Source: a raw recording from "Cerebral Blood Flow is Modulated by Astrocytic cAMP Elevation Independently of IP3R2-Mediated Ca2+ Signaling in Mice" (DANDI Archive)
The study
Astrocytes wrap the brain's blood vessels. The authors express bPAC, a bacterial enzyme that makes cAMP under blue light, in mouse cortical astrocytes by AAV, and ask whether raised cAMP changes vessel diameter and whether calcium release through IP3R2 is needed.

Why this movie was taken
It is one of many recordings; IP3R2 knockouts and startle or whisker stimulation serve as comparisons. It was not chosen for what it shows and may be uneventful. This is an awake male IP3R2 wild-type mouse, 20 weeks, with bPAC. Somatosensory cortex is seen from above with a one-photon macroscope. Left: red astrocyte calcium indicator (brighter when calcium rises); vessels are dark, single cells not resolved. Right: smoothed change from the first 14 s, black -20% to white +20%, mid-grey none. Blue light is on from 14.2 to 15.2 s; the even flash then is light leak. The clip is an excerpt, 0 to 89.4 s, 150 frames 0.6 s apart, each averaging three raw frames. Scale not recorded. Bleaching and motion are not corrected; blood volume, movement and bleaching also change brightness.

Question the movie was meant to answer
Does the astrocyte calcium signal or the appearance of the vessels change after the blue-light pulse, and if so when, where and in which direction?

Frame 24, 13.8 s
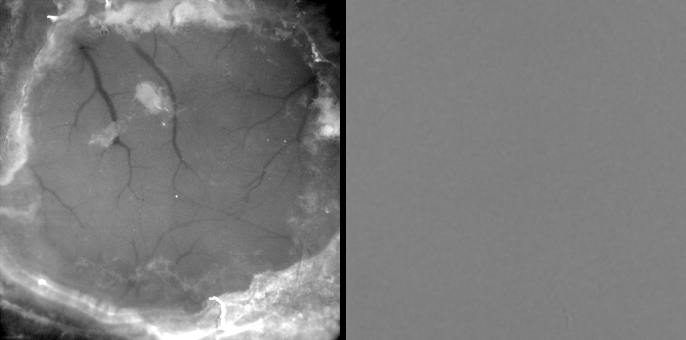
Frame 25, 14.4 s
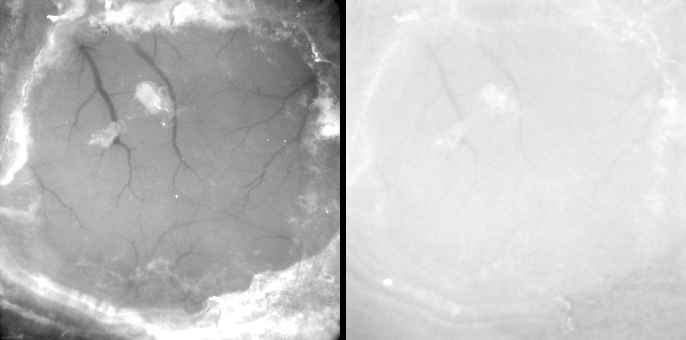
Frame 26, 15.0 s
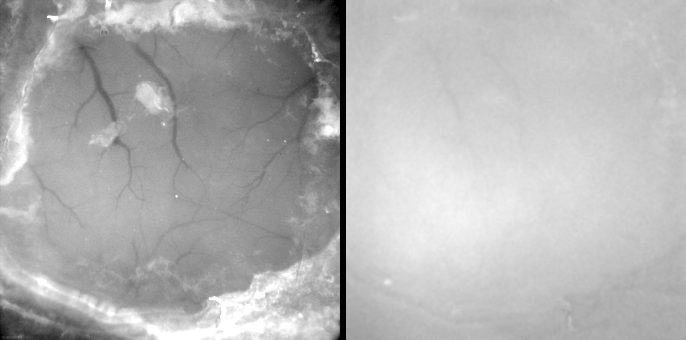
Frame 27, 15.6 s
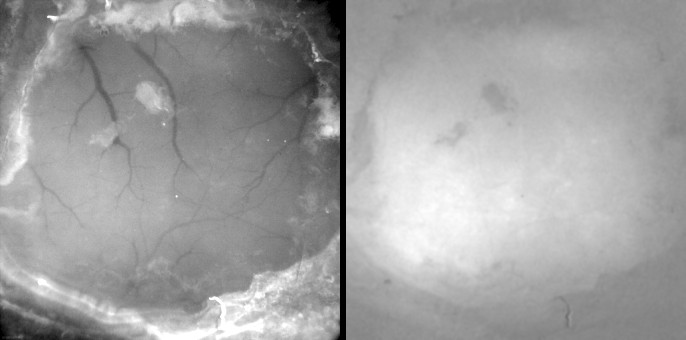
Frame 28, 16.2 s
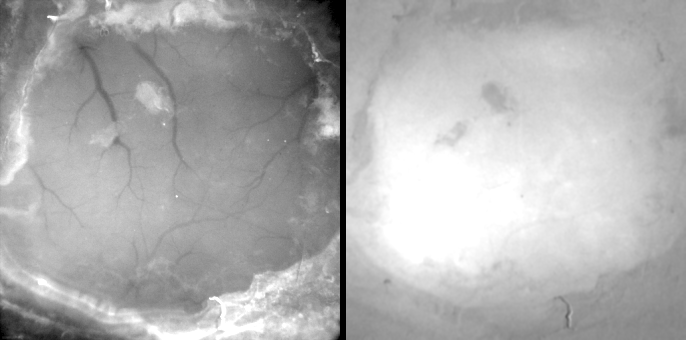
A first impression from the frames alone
Rise after the pulse has two parts: a steeply graded step, then a spatially even growth about a second later. Seen: at 15.6 s, with the flash over and the bone near baseline, the cortex is raised by about 18% in the lower leading region and about 7% in the upper cortex. By 16.2 s every part has gained roughly another 4%, with no travelling front. Known: mApple-based red indicators can brighten directly under blue light and then relax, and startle can raise astrocyte calcium widely. Inference: a local light-dose or expression-dependent step (largely optical, or bPAC-linked) may be overlaid by a network-wide calcium rise that does not scale with it. If bPAC drove the second part, it should follow the same gradient, so its evenness hints at arousal or saturation. My earlier notes record a smaller rise, also growing after the light, in an IP3R2-knockout recording.

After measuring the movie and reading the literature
Even brightening follows a patchy light response
After a one-second blue flash, the astrocyte calcium indicator in one mouse first brightened unevenly across the window and then gained nearly the same amount everywhere in the next half second; none of four other flash recordings showed that evenness, and its cause could not be determined.

What could not be tested comes first: no bPAC-free or indicator-only recording, body-movement record or raw 0.2 s data was available, and the source paper could not be opened. The cause of the even growth is therefore unsettled.

What is seen holds in this movie. After the blue pulse the astrocyte indicator was up 17.7% in lower-left cortex and 7.1% in upper cortex. In the next 0.6 s cortical blocks gained 4.24 +/- 0.31%, unrelated to that gradient (slope 0.004) and larger than later fluctuations (at most 1.73%). Bone gained 74-127 counts and debris 153-205, against 205 in cortex, so part may be scattered or common light. With a large camera offset the growth is slightly upper-weighted.

The evenness is in 1 of 5 pulse movies. In the same mouse's other recording, another wild type and the knockout, growth follows the gradient, and 081 shows no net growth. It lasts one interval: next, the strong area has stopped and the upper cortex still gains.

Two time courses are needed: a uniform term improves held-out prediction over one map in 5 of 5 movies. This supports the reader's split as description, not its mechanism. A delayed rise in weakly driven areas does slightly better in this movie (2.77 vs 2.96% of mean) and in 3 of 5, but has an extra parameter and loses in 071 and the knockout. Tying delay to amplitude, the simplest form of my reading, is worse than map + uniform in 5 of 5 at zero offset, and 081 has the opposite delay trend. I keep the single delayed rise at about 40%, with a graded response plus broad added signal at about 35%.

Arousal is live: small image shifts begin in this interval, and the same mouse was still in 071. Against it, the largest shift comes later, 080 grew with little movement, and the later broad event here is not even.

The largely optical step is weakened, not excluded. The same mouse with similar leak responded 3.6 times less with the same map, although baseline brightness differed; frame 25 leaves room for an optical part. Brightness keeps rising after light-off, unlike relaxing R-GECO1.

Nearest opened paper: PMC10487464, light-evoked astrocyte calcium via Opto-alpha1AR. Startle-evoked rises and photoswitching are known. What remains new is one brief even interval in one recording; averaging three frames sets where it is cut, but cannot by itself make two time courses.

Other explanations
1. Graded response plus a broad added component (arousal/startle calcium, movement or another window-wide signal), about 35%, nearly equal to my reading. FOR: map + uniform beats one map in 5 of 5; image displacement in the main movie is 0.061 px/frame at 27->28 and 0.231 at 29->30 (baseline p95 0.019), while the same mouse in 071 stayed at or below 0.022 and showed less, less even growth; bone shares part of it. AGAINST: displacement is sub-pixel and largest after the growth; 080 grew 3.77% with 0.036 px/frame; even growth in 0 of 4 others; this movie's own late broad event is upper-weighted (r -0.50 with the pulse map) and pulse + late-event mixing fits worse than a constant (0.56 vs 0.27%). No arousal record.
2. Step mainly indicator photoactivation, about 12%; a contribution is not excluded. FOR: known for mApple indicators; indicator unnamed; in leak frame 25 up to 20% of the main frame-27 gradient, and up to 53% of that in 071, could be present (inferred from r and SD; 3% and 10% when F0 is regressed; 0.29 in 104 but r only 0.10). AGAINST: same mouse, similar leak (781 vs 853 counts), same map (r 0.97), yet 3.6-fold different response (569 vs 159), though F0 also differs (4827 vs 4135) and blue dose was not recorded; brightness still rises after light-off, whereas R-GECO1 relaxes with 0.56-1.0 s constants.
3. Residual leak in frame 27: under 2%; bone is lower at 27 than at 28-29.
4. Other (blood volume, neuronal or transmitter relay): about 11%.

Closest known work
Nearest opened: PMC10487464, brief blue light on the cortex of astrocyte Opto-alpha1AR mice raises astrocyte calcium for about 30 s, with a similar macroscope and 465 nm LED for vessels. Same: optogenetic light on mouse cortical astrocytes. Differs: Gq receptor not bPAC; no graded/even split in the passages read.
PMC4846379 (opened): jRGECO1a and R-CaMP2 brighten under blue light without calcium; jRCaMP1a does not. PMC3586699 (opened): R-GECO1 photoactivation, 0.56-1.0 s relaxation. Both are the optical confound, without astrocyte bPAC.
PMC6981284 (opened): air-puff startle raises cortical astrocyte calcium without detectable cAMP; supports the arousal rival.
PMC8019746 and PMC12440239: not opened, abstracts only.
Left as new: only the one-movie, one-interval evenness, cause unknown.

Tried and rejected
One map, one time course: rejected. Clipping as source: rejected, left panel used. Residual leak: rejected by bone. Late-event mixture: worse than a constant. Startle movie as template: no usable event. Latency tied to amplitude: did not beat map + uniform at zero offset in any of 5. My earlier statement that latency 'fits as well' was in-sample and hid its extra parameter; narrowed here.
PROCESSING: 3-frame averaging blurs a 0.3 s latency into an amplitude difference at frame 27, and mixes leak with signal in frame 26, so step and growth are cut at an arbitrary time; averaging alone cannot create two time courses from one. Percent of raw brightness includes an unknown offset, which can make evenness look tighter. Resizing and the 0-89 s excerpt do not matter here. Projection of depth by one-photon light, and scatter, can spread a local signal and add an even part; not testable.

